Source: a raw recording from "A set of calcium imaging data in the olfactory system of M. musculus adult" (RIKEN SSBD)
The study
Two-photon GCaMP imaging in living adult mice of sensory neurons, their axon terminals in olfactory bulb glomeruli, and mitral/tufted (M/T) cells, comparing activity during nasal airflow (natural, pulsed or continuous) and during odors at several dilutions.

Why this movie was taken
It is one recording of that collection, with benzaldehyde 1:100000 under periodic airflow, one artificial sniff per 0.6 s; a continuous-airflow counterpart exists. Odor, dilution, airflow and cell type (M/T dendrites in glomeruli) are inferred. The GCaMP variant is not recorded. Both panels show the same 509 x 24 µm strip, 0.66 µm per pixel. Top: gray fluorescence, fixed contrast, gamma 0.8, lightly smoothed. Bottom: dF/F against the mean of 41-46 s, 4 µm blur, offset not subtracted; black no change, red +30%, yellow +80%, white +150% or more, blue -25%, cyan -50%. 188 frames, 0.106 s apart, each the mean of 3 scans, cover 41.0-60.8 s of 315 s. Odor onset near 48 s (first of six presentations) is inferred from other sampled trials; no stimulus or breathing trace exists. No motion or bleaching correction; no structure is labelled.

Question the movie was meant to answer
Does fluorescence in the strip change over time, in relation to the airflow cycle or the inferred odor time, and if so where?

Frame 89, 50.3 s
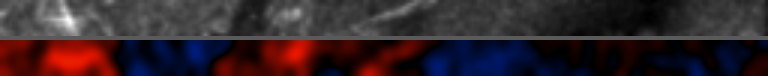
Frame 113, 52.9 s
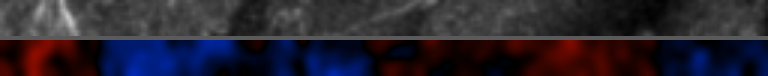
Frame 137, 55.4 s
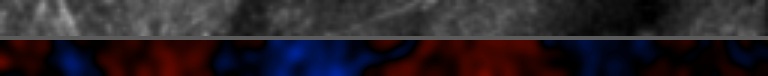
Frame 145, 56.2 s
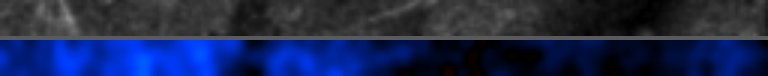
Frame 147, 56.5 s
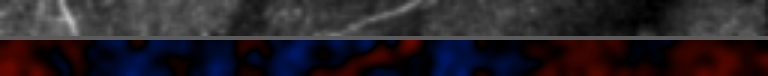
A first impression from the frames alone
After the odor, the airflow pulses recover within seconds while the floor between sniffs stays low for about 10 s. Seen: before the first gap, calcium falls about 26% below its mean by 50.7 s and nearly stops pulsing until about 51.6 s. It then regains swings near pre-odor size by 53-55 s, while its cycle average is still about 10-13% low at 55 s and 7% low at 59 s. Neuropil beyond the shaft is near or above its mean for much of this time. Inference: two processes may be at work, a short block of sniff-evoked input (receptor adaptation or presynaptic inhibition) and a slower loss of tonic calcium or tonic firing (afterhyperpolarization or lasting inhibition). A single indicator decay would not separate pulse size from floor like this. Bleaching or slow focus drift could mimic the slow part, although either would have to spare one domain.

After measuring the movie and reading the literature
After odor, glomerular calcium dips and recovers slowly
After one brief odor, the more strongly responding parts of a mouse olfactory bulb strip mostly stayed dimmer and pulsed more weakly with each artificial sniff for seconds, and this single presentation does not show that pulse size and average level recover by separate processes.

The decisive tests, repetition over the other five presentations and a blank trial, cannot be run: the excerpt holds one presentation and ends at 60.8 s, before full recovery. All that follows is N=1.

Mitral/tufted dendrites brighten slightly with each artificial sniff and strongly for about 1.5 s with odor. The first reader proposed that afterwards the sniff pulses recover within seconds while the level between sniffs stays low for about 10 s, implying two processes.

The depression is real. Neuropil before the first gap falls 22% below its pre-odor mean and is still 6% low over the last four cycles; 16 of 24 bins across the strip dip. Little x-y motion, no saturation outside the odor, and spared neighbours argue against artefact. The continuous-airflow movie repeats a weaker drop in 15 of 24 bins, although there the left edge falls too.

The claimed dissociation is not established. Pulses nearly vanish for one cycle (0.29), jump to 0.76, then average 0.63 at 53-55 s, when they were said to be near normal. Recovery constants are 6.6 s for the mean and 5.6 s for pulses, with one shared constant adequate (p=0.57). A shared constant is rejected in only 1 of 16 dipping bins. Simulated pulse recovery in 1.5-3 s would have been detected.

Several results lean the other way. With a free end level, the mean recovers in 3 s onto a lasting offset of -0.057, while pulses need no offset. In 3 of 3 domains a larger share of the early deficit remains in the mean than in the pulses, but no interval excludes zero. The domain just after the gap may lag in its mean; its pulses, however, stay at 0.32 of normal at 53-55 s, contrary to the title.

I favour one local depression that lowers pulses and level together. Its depth follows the local odor response, except beyond the shaft, which responds without dipping. Cause is untested: adaptation, less glutamate release, inhibition, excitability or indicator after-effects.

Could processing create it? Averaging three scans (0.106 s) blurs 0.6 s pulses slightly but equally before and after. The uncorrected offset shrinks percentages but scales mean and pulses alike. The 4 µm blur, 8-bit colour decoding and neuropil scatter can mix neighbouring domains. The short excerpt hides the final level, which is exactly what the two-process claim needs.

The nearest paper opened, PMC8474650, reports seconds-scale M/T adaptation; PMC4585128 and PMC8059884 report related reductions. Left as new is only this side-by-side time course. The probable source paper could not be read.

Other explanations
1. Two processes, short input block plus slow tonic loss. For: 0.29 to 0.76 in one cycle; lasting C-mean offset; larger residual in mean in 3 of 3 domains. Against: amplitude then sits near 0.6-0.7 and climbs with the mean; no domain's interval separates them. The one-cycle near-silence may include the tail of odor-signal decay. About 20%.
2. Slow baseline drift in the responding domains added to one depression, which could make the lasting offset. A and F are flat in the main movie, but A falls in the continuous one. No blank trial. About 8%.
3. Focus shift or movement. Against: no x-y shift, neighbours spared; a z shift is not measured directly. About 3%.
4. Uniform bleaching. Against: partial recovery, spared domains. About 1%.
5. Olfactometer after-effect. Against: A and F keep their pulses; residual odor acting on particular domains is not excluded. About 8%.
6. Indicator or calcium-extrusion after-effect: not excluded; one of the undetermined causes of the best explanation.

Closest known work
Nearest opened: PMC8474650 (passages only): M/T adaptation to repeated odor on a seconds scale, beyond adaptation of nerve terminals. Same: odor lowers later M/T signal. Differs: tests repeated odor; no sniff-pulse or floor analysis in passages read.
PMC4585128 (passages): GCaMP2 glomerular odor responses reduced for minutes after 30 s odor, attributed to receptor-neuron adaptation. Differs: odor tests, minutes.
PMC8059884 (passages): M/T suppression often with glutamate below baseline. Differs: during odor up to 0.5 s after.
PMC7378796 (passages): sniff-locked OB GCaMP signals. Differs: no post-odor recovery in passages read.
PMC4672005 (passages): M/T adaptation; cites Patterson 2013 'afterimage' (not read).
PMC8275716 (passages): inhibitory M/T calcium responses; no post-odor undershoot in passages read.
Left as new: only the side-by-side time course of airflow-pulse size and level after one odor presentation.

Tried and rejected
Motion by cross-correlation with a known-shift control (a first attempt, a check, failed on a library argument). Bleaching and drift from spared domains. Separate versus shared recovery constants, per bin; four cycle phases, two start times, several amplitude measures, simulated power; free end level (the D fits are uninformative); proportionality and residual deficits. Saturation outside the odor. The 0.94 cycle near 55 s as full recovery: rejected, since later cycles fall back. Literature searches found no paper separating pulse size from floor.

